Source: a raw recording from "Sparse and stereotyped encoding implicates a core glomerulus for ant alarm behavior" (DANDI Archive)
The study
The authors image odour-evoked calcium signals in the antennal lobe, the brain's first smell centre, of living clonal raider ants (Ooceraea biroi). They ask how alarm pheromones are represented across its glomeruli and how alike this is between individuals.

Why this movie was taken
It is one of many recordings in which ants received alarm pheromones, general odorants or paraffin oil (negative control). Here a worker 92-99 days into adulthood (clonal line B; ie1-DsRed, ObirOrco-QF2, 15xQUAS-GCaMP6s) gets 12% 6-methyl-5-hepten-2-one from 2.3 to 7.3 s. GCaMP6s in olfactory sensory neuron axons brightens as calcium rises. Right antennal lobe; up is lateral, right is anterior, though the picture may be rotated or mirrored. Two-photon, 40 volumes about 1.2 s apart, 0-47.18 s; 0.385 µm per pixel, each panel about 148 µm wide. Left: fluorescence, dim planes brightened. Right: rise over the first two volumes, black 0% or less to white +173%; falls are not shown. Both are maximum projections of 8 of 33 planes (35-140 µm deep, 15 µm apart), so depth is lost and glomeruli between planes may be missed. Sideways movement was corrected; bleaching and depth drift were not, and movement can cause speckle, patches or bright edges at right.

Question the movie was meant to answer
Does this odour change calcium in the antennal lobe, and if so where, when and for how long?

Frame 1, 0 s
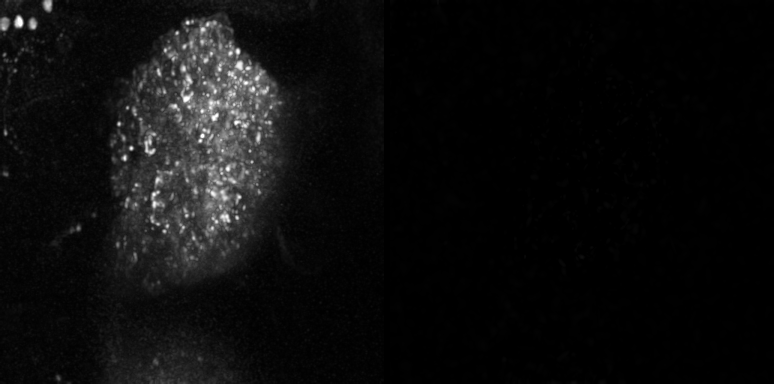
The antennal lobe is resting before odour arrives, its olfactory sensory neuron axons holding GCaMP6s at baseline calcium. These axons come from the antenna and carry the reporter through Orco, the co-receptor shared by odorant receptor neurons. In insects generally, neurons with the same receptor converge on one glomerulus, where they synapse onto projection neurons and local interneurons. Clonal raider ants have about 500 glomeruli, so the labelled terminals pack the lobe as a dense, grainy oval; the bright specks are probably axon swellings and terminal clusters, and their baseline brightness reflects reporter amount and resting calcium together. Single glomeruli cannot be outlined in this depth-flattened view. A few bright round bodies outside the lobe look like cell somata, but sensory neuron somata lie in the antenna, so their identity is uncertain.

At 2.3 s, 6-methyl-5-hepten-2-one, a ketone alarm pheromone, will reach the antenna. If it opens particular receptor–Orco channels, the matching axons should fire, calcium should enter their terminals, and GCaMP6s should brighten in those glomeruli only. For now the rise map is almost black with faint scattered flecks, which fits the absence of stimulus, though this volume also helps define the baseline and so must sit near zero.

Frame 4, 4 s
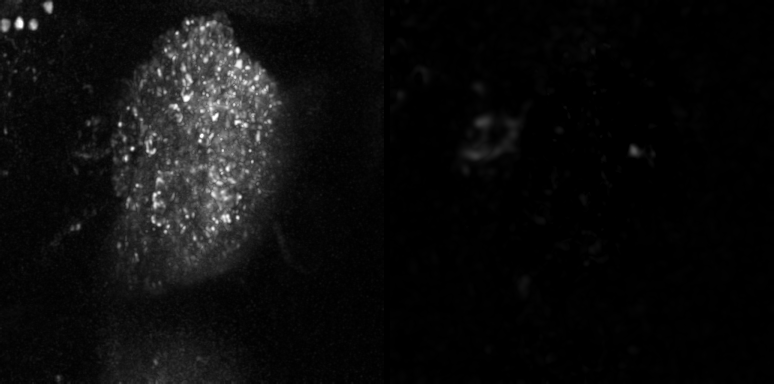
Most of the antennal lobe is still near baseline, and no odour response can be told apart yet. The sensory axons in the lobe hold their resting calcium just over one second after the valve opened, perhaps because the ketone has only begun to reach the antenna.

The strongest change lies just outside the dense neuropil. There a loop of fine beaded processes, about 20 µm across, comes into view. It is absent at 0 s, already faintly visible at 1 s, before odour onset, and clearer with each volume to 4 s. Its beads look like axon swellings, and the loop is larger and thinner than a filled glomerulus, so it is probably a group of GCaMP6s-labelled axons. Starting before the odour, it is more likely to be moving into a sampled plane or firing spontaneously than answering the ketone. In a repeat trial of this odour in the same ant the loop does not appear, whereas it does, faintly, in a trial with another alarm pheromone, so it is not tied to this ketone.

A compact spot about 3.5 µm wide, well inside the opposite side of the lobe, appears in a single step at 2 s and then stays level. It is the size of one axon swelling, and a step without further growth fits movement better than calcium building up. The remaining flecks change between volumes and look like noise.

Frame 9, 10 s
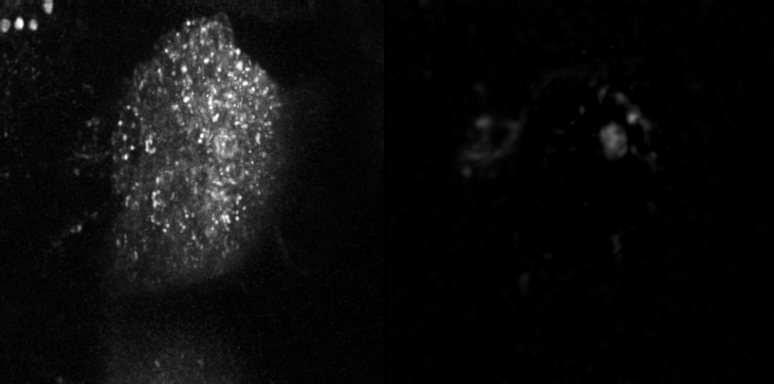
A glomerulus inside the lobe has probably begun the odour response, as its sensory axons load with calcium. GCaMP6s first rises there faintly around 6 s, is clear by 7 s, and by 10 s fills a rounded patch about 9 by 12 µm, up by roughly a third and also visible in the fluorescence. Its compact, filled shape and steady growth in one place fit axons sharing one receptor type, and a repeat trial in the same ant brightens the same place from about 6 s. The onset roughly 4 s after valve opening is usual for this kind of preparation, where volumes 1 to 5 served as a baseline before responses were typically seen (PMC11265976). Delivery time therefore probably explains most of the lag, and why the rise continues past nominal odour offset at 7.3 s.

The loop outside the lobe holds, then weakens slightly by 10 s, while a faint strand from it lengthens along the lobe's margin, as an axon bundle might. The earlier compact spot drops abruptly at 7 s, so it was not the start of this response. Faint patches far outside the lobe, near the round bodies, appear at 5 s and are gone by 8 s; they are probably brief movement. Beaded patches beside the glomerulus, strongest at 10 s, include one compact fleck about 4 µm wide. They could be responsive terminals, but the lobe's speckle also shifts, so movement remains possible.

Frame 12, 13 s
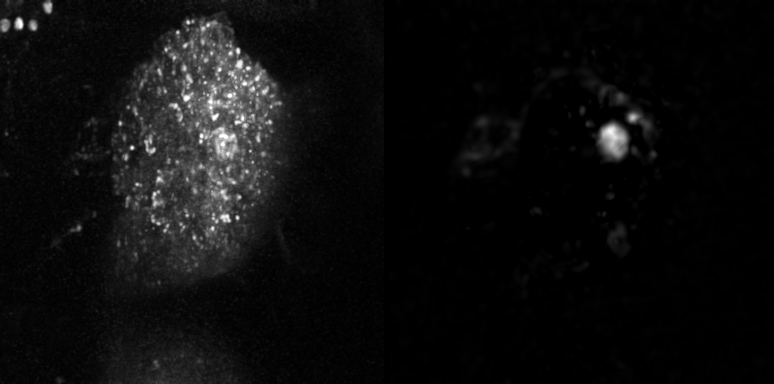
The glomerulus inside the lobe is now the dominant responder, its sensory axon terminals probably still gaining calcium. GCaMP6s brightens there in every volume, from about 35% above baseline at 10 s to about 95% at 13 s, while the patch keeps a rounded outline of about 10 by 13 µm. The signal intensifies without spreading into neighbouring glomeruli, which fits a single receptor's axons acting together.

The rise still continues almost 6 s after nominal odour offset. In this kind of preparation peak responses were measured in volumes 9 to 14 (PMC11265976), about 10 to 16 s at this recording's rate, so a climb to 13 s is not unusual. Slow delivery, lingering odour or prolonged axon firing could each contribute. Depth drift is an unlikely main cause, because the same place brightens on nearly the same schedule in a repeat trial.

The outlying loop weakens slightly, through falling calcium or loss of focus. The beaded patches beside the glomerulus strengthen to about 11 to 12 s and then hold, as does the compact fleck among them. A weak patch about 35 µm away in the lobe becomes clearer. A patch in the same place also brightens from about 10 s in the repeat trial, so it may be a second, weakly responding glomerulus.

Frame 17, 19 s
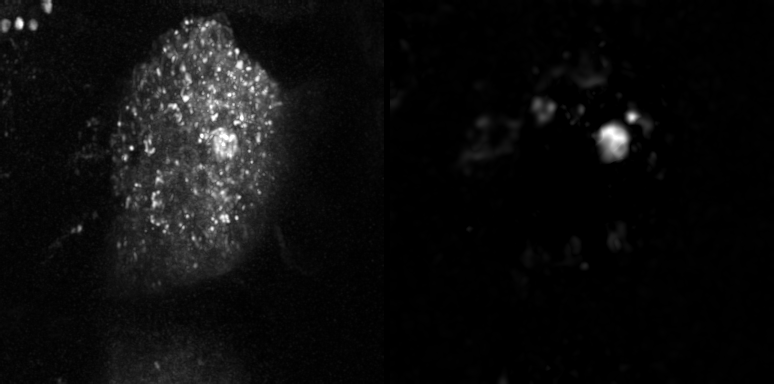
The main glomerulus still holds high calcium in its sensory axon terminals, about 12 s after odour offset. Its GCaMP6s rise pauses and dips slightly at 16 to 17 s, then climbs again by 18 to 19 s to about 110% above baseline, within nearly the same outline. The upper part gains most, and the lower part rises a little too. Continued axon firing, from lingering odour or slow receptor shut-off, could sustain this; in fly olfactory receptor neurons too, some odour-evoked axonal calcium responses outlast the odour (PMC5960692). The dip and uneven gain could also reflect small shifts of the sampled plane within the glomerulus.

Beside it, the compact fleck keeps brightening while most of the beaded patches weaken. At about 4 µm it is too small to be a whole glomerulus like the main one, and it does not brighten in a repeat trial, so it is not a secure odour response.

A new cluster about 9 µm wide appears 30 µm away toward the outlying loop, faint at 18 s and clear at 19 s. It too is absent from the repeat, and so late an onset points to spontaneous activity or movement. The loop stays weak but no longer clearly fades. The faint patch 35 µm away fluctuates without net growth in these volumes, so it remains only a possible weak responder.

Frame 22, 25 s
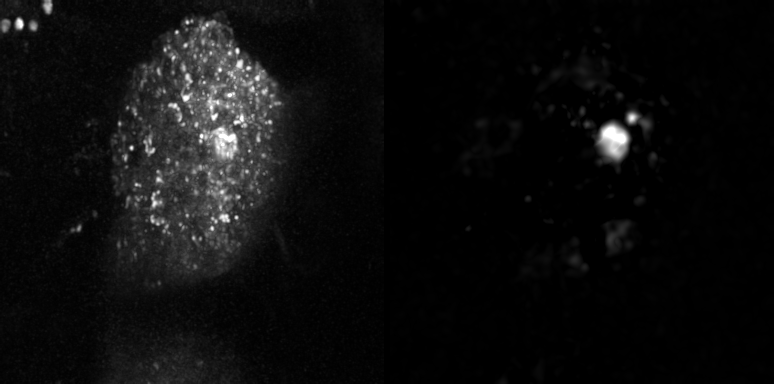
The main glomerulus keeps its sensory axon terminals loaded with calcium almost 18 s after odour offset. GCaMP6s there is still creeping up, from about 110% above baseline at 19 s to nearly 130% at 24 to 25 s. The upper part looks more uniform partly because the rise map reaches its ceiling there, so its true peak is hidden. The same glomerulus also stays high at this time in a repeat trial, so lasting calcium, not chance drift, is the better explanation. From 22 s a short tail projects from the lower edge, perhaps part of an incoming axon bundle or the glomerulus's edge entering a sampled plane. The compact fleck beside it also holds.

The late cluster 30 µm away behaves differently: it weakens from 21 s and is nearly gone by 25 s. Such a brief, late signal fits spontaneous activity or movement better than a sustained odour response. The outlying loop resumes fading, through falling calcium or drift.

The patch 35 µm away broadens to about 11 by 9 µm, close to the main glomerulus in size, and brightens to roughly 15% above baseline. It could be a second, weak and slow odour response, since the same place brightens in the repeat, although its irregular, straight-edged shape shows that movement also affects it.

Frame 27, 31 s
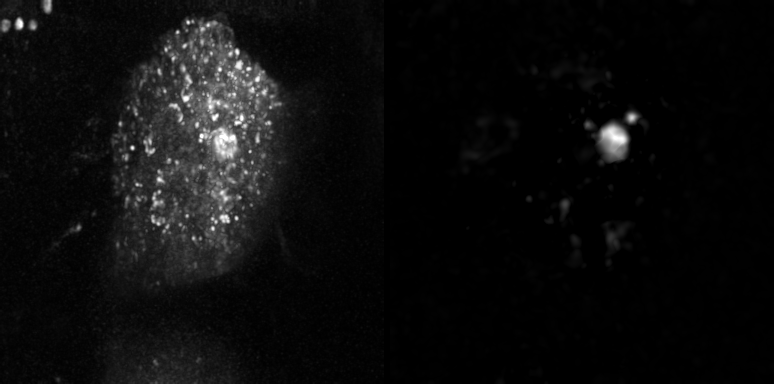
The main glomerulus still holds raised calcium in its sensory axon terminals more than 20 s after odour offset, and whether it has begun to recover is unclear. Its GCaMP6s rise stays near 125% above baseline to 29 s, then drops to about 100% by 31 s as the brightest upper zone shrinks. Weakening axon firing would let pumps and exchangers clear calcium. Yet the fluorescence averaged over the glomerulus hardly changes, with the upper part dimming as the lower part brightens, so a change in the sampled slice may explain much of the drop. The compact fleck beside it also falls and fluctuates by a similar proportion.

A narrow streak about 30 µm away appears at 29 s and persists, weakly, to 31 s. It lies at a similar distance from the main glomerulus as the earlier late cluster but in another direction, about 40 µm from that cluster, so these are different terminals. An onset more than 20 s after the odour does not suggest an odour-locked response. The weak patch 35 µm away stops growing and dims slightly, and the loop outside the lobe is barely visible.

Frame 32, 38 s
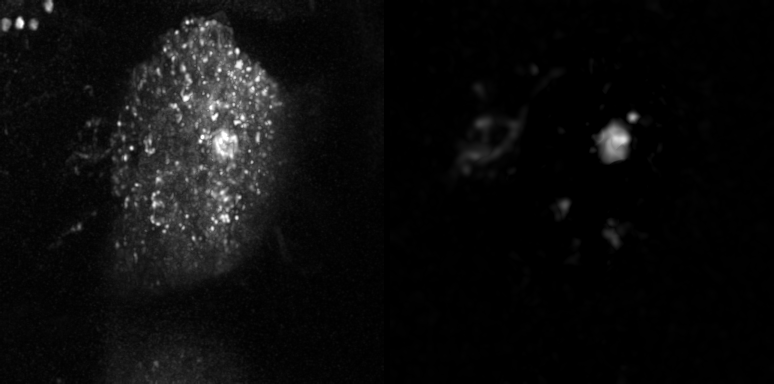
The main glomerulus still holds raised calcium in its sensory axon terminals about 30 s after odour offset. Its GCaMP6s rise steps down between 31 and 33 s, to just under 90% above baseline, then stays level to 38 s. The step is confined to the upper part, while the lower part brightens, and overall fluorescence is unchanged, so it looks more like a small shift of the sampled slice than calcium clearance. The steady level afterwards gives no sign of recovery. Lingering odour or prolonged firing could sustain it, and the repeat trial also shows no recovery at this time. The compact fleck beside it declines by about a quarter from 31 s.

The outlying loop returns in the same volume as that step. It brightens from 33 s, grows to about 34 s and then holds, while the strand along the lobe's margin reappears from 34 to 35 s. The loop also becomes clearer in the fluorescence, so bleaching was not the main cause of its earlier fade. Renewed calcium in these axons is possible, but several small patches beside the main glomerulus vanish as the loop returns, and the lobe's speckle shifts back toward its starting pattern, so a small depth shift is the likelier cause.

The streak 30 µm away also jumps at 33 s into a compact spot about 5 µm long and persists to 38 s; a jump shared with the loop again points to a focus change.

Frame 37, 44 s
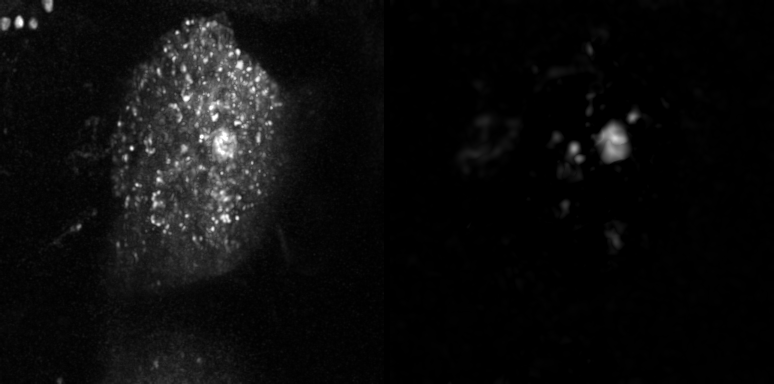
The main glomerulus still holds raised calcium in its sensory axon terminals more than 36 s after odour offset. GCaMP6s there dims only slightly overall, to a little over 80% above baseline, while its internal bright band shifts, so no clear recovery occurs. Lingering odour or prolonged firing could sustain it. The compact fleck persists too, weaker than at 38 s.

The outlying loop fades again from about 40 s. As it does, a cluster of small spots, each about 4 µm wide, emerges at 41 s about 15 µm from the main glomerulus, strengthens by 42 s and persists to 44 s. A faint patch near the lobe's narrow end appears at 42 s and weakens by 44 s. The small spots also brighten strongly in the fluorescence and could be terminals firing spontaneously, but their onset is over 30 s after odour offset and they do not appear at this time in a repeat trial. Small spots and loop have now replaced each other in both directions, which strengthens the case for small depth movements over renewed odour-driven calcium. The late site 30 µm away falls to about half its 38 s level.

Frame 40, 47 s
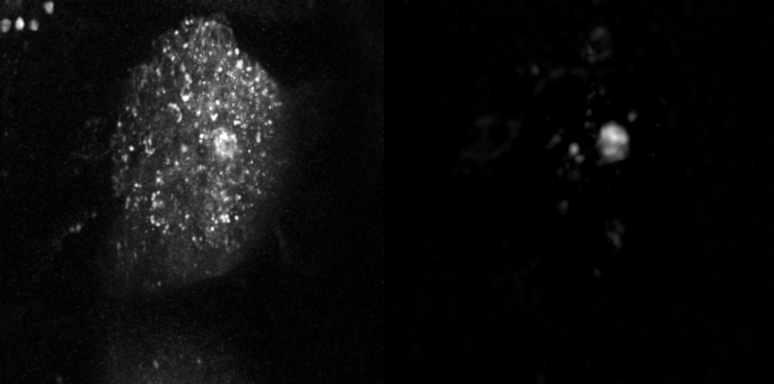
The main glomerulus ends the recording with calcium still raised in its sensory axon terminals, about 40 s after odour offset. GCaMP6s there stays 85 to 90% above baseline while the internal pattern shifts, leaving the upper half brightest at 47 s. The compact fleck keeps dimming while the main glomerulus holds, so the two probably do not share one lasting drive.

The outlying loop fades further, yet a strand curving along the lobe's margin strengthens to 46 s and weakens only slightly by 47 s. The two are therefore not rising and falling as one unit, whether through calcium or focus. The small-spot cluster persists, slightly dimmer, and the faint patch near the lobe's narrow end, which came and went earlier, is seen again in the last volume.

Overall, the likeliest odour response is one glomerulus rising from about 6 s and not recovering by 47 s. A repeat trial of this ketone in the same ant shows the same glomerulus rising from about 6 s and still bright at the end, which makes chance depth drift a poor explanation for the response, though small shifts clearly alter its fine pattern. A paraffin oil trial would still be needed to show that the ketone itself, rather than the air pulse, is the cause.

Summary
Olfactory sensory neurons carry odour signals from the antenna into the antennal lobe. In insects generally, neurons sharing a receptor converge on one glomerulus, so an odour's identity appears as the set of glomeruli whose axon terminals gain calcium. Here Orco-driven GCaMP6s reports that calcium.

The lobe was near baseline at 0 s. A loop of beaded processes outside its dense neuropil came into view at 1 s, before the odour, and was stronger by 4 s. One glomerulus inside the lobe brightened faintly at about 6 s, clearly by 7 s, and continued after nominal odour offset at 7.3 s. By 11 to 13 s it filled a patch about 10 by 13 µm. Its rise reached about 95% at 13 s and nearly 130% at 24 s, stepped down between 29 and 33 s, then held at 80 to 95% to 47 s. Its overall fluorescence barely changed across that step, so a shift in the sampled slice may explain it as well as partial recovery would.

A compact fleck about 4 µm wide beside the glomerulus was bright from 10 s and weak by 47 s. A weak patch 35 µm away grew to roughly 15% at 24 to 29 s. The loop faded, returned at 33 to 38 s and faded again, and other small sites appeared late, probably through depth movement.

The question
The movie answers most of it. Calcium very probably rises in one glomerulus, perhaps with a second, weak one 35 µm away, while most of the sampled lobe shows no sustained rise. The 0, 10 and 25 s frames show this best. The rise begins about 4 s after nominal odour onset, a lag usual for this preparation (PMC11265976) and probably due mostly to odour delivery. It outlasts the recording, so its full duration is unknown.

The fixed place, stable outline and matching fluorescence support a real calcium signal. A repeat of the same odour in this ant shows the same glomerulus rising from about 6 s and still high at 47 s, with the weak patch in the same place. Another ant given this ketone also brightens a glomerulus-sized patch in a similar part of its lobe from about 8 s to the end, despite more movement. With 4-methyl-3-heptanol in this ant the main glomerulus only dims, which suggests selectivity, although it may have started that trial already raised. Such sparse activity fits earlier reports that alarm pheromones activate only a few of about 500 glomeruli (PMC11265976). Without paraffin oil, an effect of the air pulse cannot be excluded. The loop, the fleck and the late sites are not convincing odour responses. Decreases are not shown, and glomeruli between planes may be missed.

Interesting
1. The main glomerulus stays active for at least 40 s after odour offset. Odour may linger at the antenna, or receptor activity or axon firing may outlast it; some fly olfactory receptor neuron axons also show calcium responses that outlast the odour (PMC5960692). I am confident of the lasting signal, given the repeat, but not of its cause. Measure odour at the antenna, vary pulse length and record for several minutes.

2. The compact fleck, about 12 µm away, rises with the main glomerulus but declines late and does not brighten in the repeat trial. At 4 µm it is more likely a cluster of axon swellings shifting in focus than a second glomerulus. Confidence is moderate. Denser depth sampling would separate these.

3. The loop and marginal strand lie outside the dense neuropil and come and go. The loop starts before the odour, is absent in the repeat, and returns as the lobe's speckle shifts back toward its starting pattern, so changing focus is likely. They are probably sensory axons, but their identity is uncertain. Trace them in a high-resolution stack, then record without odour alongside a calcium-insensitive marker.

